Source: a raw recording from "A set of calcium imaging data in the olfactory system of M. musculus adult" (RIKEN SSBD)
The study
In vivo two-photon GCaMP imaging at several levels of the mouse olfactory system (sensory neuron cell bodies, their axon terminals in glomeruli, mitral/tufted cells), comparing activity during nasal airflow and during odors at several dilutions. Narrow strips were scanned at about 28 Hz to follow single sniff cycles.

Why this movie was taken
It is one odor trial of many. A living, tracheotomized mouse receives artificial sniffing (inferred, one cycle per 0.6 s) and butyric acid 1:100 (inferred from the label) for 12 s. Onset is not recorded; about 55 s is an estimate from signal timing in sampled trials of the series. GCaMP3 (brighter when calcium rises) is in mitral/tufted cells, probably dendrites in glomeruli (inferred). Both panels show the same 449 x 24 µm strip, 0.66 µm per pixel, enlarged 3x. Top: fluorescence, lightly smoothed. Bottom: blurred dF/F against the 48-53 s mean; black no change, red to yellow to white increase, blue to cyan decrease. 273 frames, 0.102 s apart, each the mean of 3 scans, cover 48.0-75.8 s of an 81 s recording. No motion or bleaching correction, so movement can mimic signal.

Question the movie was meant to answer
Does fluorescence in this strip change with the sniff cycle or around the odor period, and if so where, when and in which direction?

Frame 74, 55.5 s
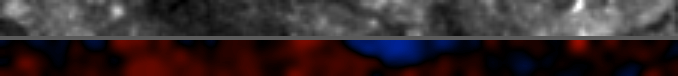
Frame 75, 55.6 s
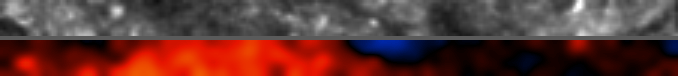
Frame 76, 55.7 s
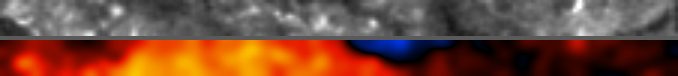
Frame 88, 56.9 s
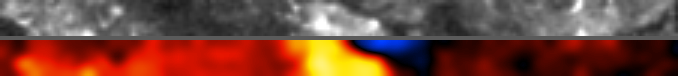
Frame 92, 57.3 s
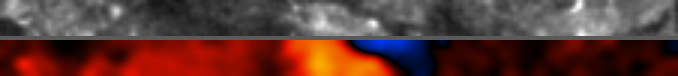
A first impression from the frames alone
Odor holds an airflow-driven glomerulus near its own airflow trough. Seen: at 55.5 s, in its ordinary trough, the patch is about 12% below baseline. It then stays about 12-17% low, with its crests almost erased, instead of falling much further. The dip does not deepen with central volleys. Inference: the floor may be what remains when the airflow-driven component is removed, so odor may abolish input (for example antagonism at the receptor or suppressed sensory release) and need not actively drive dendritic calcium below rest. An indicator floor or background light would also limit the depth.

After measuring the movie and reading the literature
Odor flattens an airflow-paced glomerulus below its troughs
In four trials on one spot of one mouse's olfactory bulb, butyric acid nearly flattened the rhythm that each puff of nasal air normally produces there; in three of the four the light settled slightly below its usual between-puff low, partly recovered late in the odor, and then rebounded when the odor ended.

What could not be tested comes first: these clips have no airflow-off period, glutamate signal, sensory-axon signal or blank trial, so neither the zero-drive level nor the site of the loss can be measured. The evidence is one patch in four trials of one field.

The bright patch beside the excited central glomerulus pulses with each artificial sniff. During butyric acid its rhythm falls to about a quarter early on, in 4 of 4 trials, then partly recovers; after odor it overshoots. Movement, clipping and drift do not explain the main movie: shift is under 0.4 px, position-matched frames show the dip, and surrounding tissue brightens. Three-scan averaging blunts each pulse by about 5%, too little to matter.

The reader's wording fails for the early odor period. In the three stable trials every early cycle mean (18 of 18) lies below the mean pre-odor trough, and the remaining crests sit near it. FOV1_2 is equivocal (1 of 4 cycle means) and then moves. Late in odor only 5 of 18 cycle means in the stable trials are below that trough, so 'near the trough' is then roughly right. The dip does not ease as the neighbour adapts from 0.79 to 0.50, although cycle correlations are weakly negative.

A level below troughs does not prove active suppression. A slow indicator need not reach zero drive within 0.6 s, so removing the sniff drive could produce it. Light loss does scale with each pixel's sniff amplitude, measured in an independent window (rho -0.76 to -0.92), and a sham pre-odor dip does not. But baseline brightness predicts the loss about as well, the partial correlation falls to -0.23 in one trial, and the rebound scales with sniff amplitude too. My indicator model is loose (1.1-4.4) and zero-drive extrapolation failed. I put lost sniff-paced drive as the main cause at about one half; receptor antagonism specifically is untested. Saturated lateral inhibition, lost tonic activity and an indicator floor remain.

The idea is already in print. PMC8059884 found suppressive mitral/tufted calcium usually accompanied by falling glutamate and interpreted it as reduced drive. PMC8578712 found suppression surviving GABA-B block but not glutamate-receptor block. PMC11908152 argues for interglomerular inhibition, and PMC13116878 describes airflow-dependent basal activity. What remains is a trough-referenced description of one patch. The likely source paper (Iwata et al. 2017) could not be read and may show it.

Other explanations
1. Lateral inhibition of M/T tufts or external tufted cells, saturating. FOR: onset with the neighbours' excitation, strong rebound, small negative cycle correlations. AGAINST: it does not ease when the neighbour adapts early on, which saturation would explain. About 0.4; overlaps with the best explanation, since inhibition can itself remove the pulses.
2. Added loss of tonic activity. FOR: level below troughs early in 3 of 4 trials, lower still if scatter is subtracted. AGAINST: the zero-drive level is unknown. About 0.4 as an addition.
3. Indicator floor (calcium-independent light) sets the flat level. Not a display floor: patch 0.33 against dark tissue 0.04. Untestable here, about 0.25.
4. Movement or focus: about 0.03 in the main movie; dominant in FOV1_2 after 58 s.
5. Residual rhythm is scatter from the central glomerulus. FOR: during odor the rhythm is 50-75 degrees later than before, shifted towards central phase, and is larger on the side near central (0.028 against 0.016 in main) and at the border (0.064). AGAINST: it is later than central in all four trials and differs in phase across the patch. If it is scatter, the true pulse loss is larger. Undecided.

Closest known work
- PMC8059884 (opened): nearest. Same: suppressive M/T calcium in glomeruli, usually accompanied by glutamate below baseline, interpreted as reduced excitatory drive (receptor inhibition, OSN adaptation or ET-cell inhibition). That is the reader's mechanism already in print. Differs: no comparison with sniff troughs in the passages read.
- PMC8578712 (opened): M/T suppression persists under GABA-B block and disappears with APV+NBQX; argues against presynaptic inhibition of sensory release as the main cause.
- PMC6597857 (opened): clean-air responses and inhalation-linked suppression under artificial inhalation; cites Economo 2016 (not opened).
- PMC11908152 (opened): suppressed M/T glomeruli explained by interglomerular inhibition.
- PMC7335155 (opened): odor antagonism in OSNs; mentions inhibitory responses; cites Inagaki 2020 (not opened).
- PMC13116878 (opened): partly airflow-driven basal glomerular activity that permits odor decreases.
Left as new: only the trough-referenced level and its partial recovery in one airflow-paced patch.

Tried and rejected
- My first pixel analysis (slopes 2.2-2.5, partial correlations -0.51 to -0.83) selected pixels on the outcome (dip below 0.02) and shared a baseline window. Replaced by a check: slopes 2.0-3.4, partials -0.23 to -0.84.
- Without an intercept, the dip/amplitude ratio is only 1.4-1.6.
- Zero-drive level by falling-limb regression: first values -0.205, -0.096, -0.145, -0.133, but bootstrap intervals were uselessly wide. Not used.
- FOV1_2 over the whole 56-60 s window shows no trough lowering (+0.013); only its pre-movement part leans that way.
- Scatter correction (about 0.04 gray) is a guess near a bright edge.
- Lag correlation of patch and central reflects only shared rhythm.
- Post-odor level in FOV1_4 (+0.30) is inflated by a 0.7 px shift. The rhythm is 25-35 degrees earlier after odor in 4 of 4; not pursued.
- Averaging: each frame is a mean of 3 scans and the panels are smoothed, which blunts troughs and crests. A 0.1 s average removes about 5% of a 1.67 Hz pulse of 0.07 (about 0.004), less than the 0.024-0.046 by which early odor means lie below troughs in the three stable trials (arithmetic). It could not create the pulse loss or dip. The excerpt omits any airflow-off period.

